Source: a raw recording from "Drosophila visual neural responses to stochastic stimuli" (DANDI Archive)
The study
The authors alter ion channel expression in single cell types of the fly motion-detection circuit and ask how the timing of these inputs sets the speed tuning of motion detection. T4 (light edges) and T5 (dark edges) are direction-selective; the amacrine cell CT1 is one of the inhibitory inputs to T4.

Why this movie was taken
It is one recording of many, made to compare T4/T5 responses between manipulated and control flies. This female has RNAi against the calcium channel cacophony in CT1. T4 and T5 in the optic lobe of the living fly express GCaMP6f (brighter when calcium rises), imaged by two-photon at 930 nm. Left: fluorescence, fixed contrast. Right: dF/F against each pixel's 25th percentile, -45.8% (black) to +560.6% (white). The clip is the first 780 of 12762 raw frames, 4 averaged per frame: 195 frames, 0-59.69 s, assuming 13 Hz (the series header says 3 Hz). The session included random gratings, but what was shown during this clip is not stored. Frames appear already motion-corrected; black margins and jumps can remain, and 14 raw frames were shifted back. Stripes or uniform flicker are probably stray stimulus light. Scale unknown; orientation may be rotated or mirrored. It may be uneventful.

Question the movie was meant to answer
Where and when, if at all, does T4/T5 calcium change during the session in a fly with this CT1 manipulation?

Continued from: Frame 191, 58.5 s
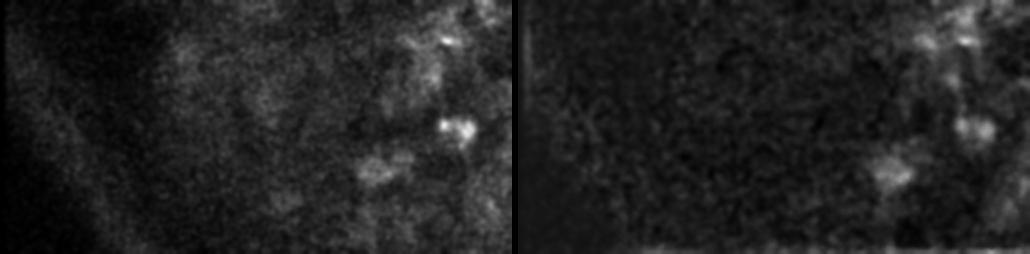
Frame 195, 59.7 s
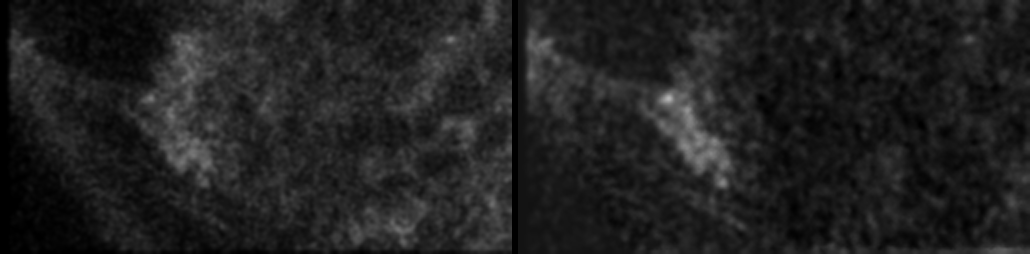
T4/T5 calcium clears from the far margin, and the response then starts again at the border of the central neuropil facing the oblique band. The marginal processes fade in place from 58.5 s and are nearly at baseline by 59.1 s. The patch above the former lower cluster decays more slowly and is still faintly raised at 59.4 s. This gradual loss at fixed sites looks like GCaMP6f decay after calcium entry stops.

At 59.4 s the strand beside the band and a faint patch at the border appear; by 59.7 s a broad strip there is bright, at about 120% dF/F, and the band's upper end has risen while the rest of the band is still low. Strip, strand and upper band end also lit together at 11.1 s, at the start of the first crossing. A third crossing away from the band is therefore probably beginning, about 12 s after the last one started 2 s or so before its end, but the clip stops before any advance can be seen. Fixed structures keep their places to within 1% of the field width, so movement adds little to the rise. These changes show when and where calcium varied, but not what CT1 contributed.

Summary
T4 and T5 neurons compare light changes in neighbouring columns and send direction signals to four lobula plate layers. CT1 inhibition normally helps shape these responses; here its release should be weakened by cacophony RNAi. GCaMP6f reports calcium in T4/T5 processes.

The population spent long periods near baseline (1.2-7.7, 14.2-20.6, 50.8-56.0 s). Its clearest responses were waves that crossed the central neuropil in about 2 s. At 11.1-13.2 and 23.1-24.9 s they ran from the border facing the oblique band toward the far margin; at 33.5-35.4 and 45.5-47.4 s they ran back. A fifth probably began at 59.7 s. Their starts are 10-14 s apart. In the first and third, strong activity also travelled along the oblique band, in step with the neuropil. Other sites stayed put: lower-edge processes held raised calcium for about four seconds (29.2-33.2 and 39.4-43.1 s), the far margin was active before several waves, and much of the population rose together near 33.2 and 57.2 s. Black margins at 12.0-12.9 s are lost coverage; the visible tissue kept its place.

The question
The movie answers where and when: T4/T5 calcium changes repeatedly, mainly as waves crossing the retinotopic neuropil in two opposite directions. Fixed structures moved by less than 2% of the field while the waves crossed about 40-50% of it, so displacement does not explain them. In four other flies of the dataset, including two more with this RNAi and an unmanipulated Mi1-driver control, waves or stepwise advances came within about a second of the same times, and in the control in the same order of directions. A shared visual stimulus is therefore the likely driver, and the waves do not depend on the CT1 manipulation. The movie cannot say what the stimulus was or give speed tuning, and without matched CT1 controls no difference in size or timing can be attributed to weakened CT1.

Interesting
1. Waves crossed twice away from the oblique band and then twice toward it. Edges or bars moving one way and then the other would recruit retinotopic positions in turn. I am confident of the order and directions, fairly sure of a moving stimulus. Test: align responses to the stimulus record and map layers and receptive fields.

2. The oblique band joined the first and third waves (about 250-370% dF/F averaged along it) but hardly the second and fourth (33 and 17%, with a quiet level near 18%), although the central neuropil responded in all four. A similar band in a second RNAi fly did the same. It may hold dendrites of one class, probably T4 in the medulla, with light and dark edges alternating; lobula and T5 is the alternative. I am confident of the pattern, moderately of the cause. Test: label T4 and T5 separately and show edges of known contrast.

3. The lower-edge sites twice kept raised calcium for about four seconds without moving. This could mean sustained or repeated input, or slow clearance, though clearance after the waves was fast, roughly halving in 0.3 s. I am fairly sure it persisted, unsure of the cause. Test: vary stimulus duration, record voltage, and compare with matched control flies.

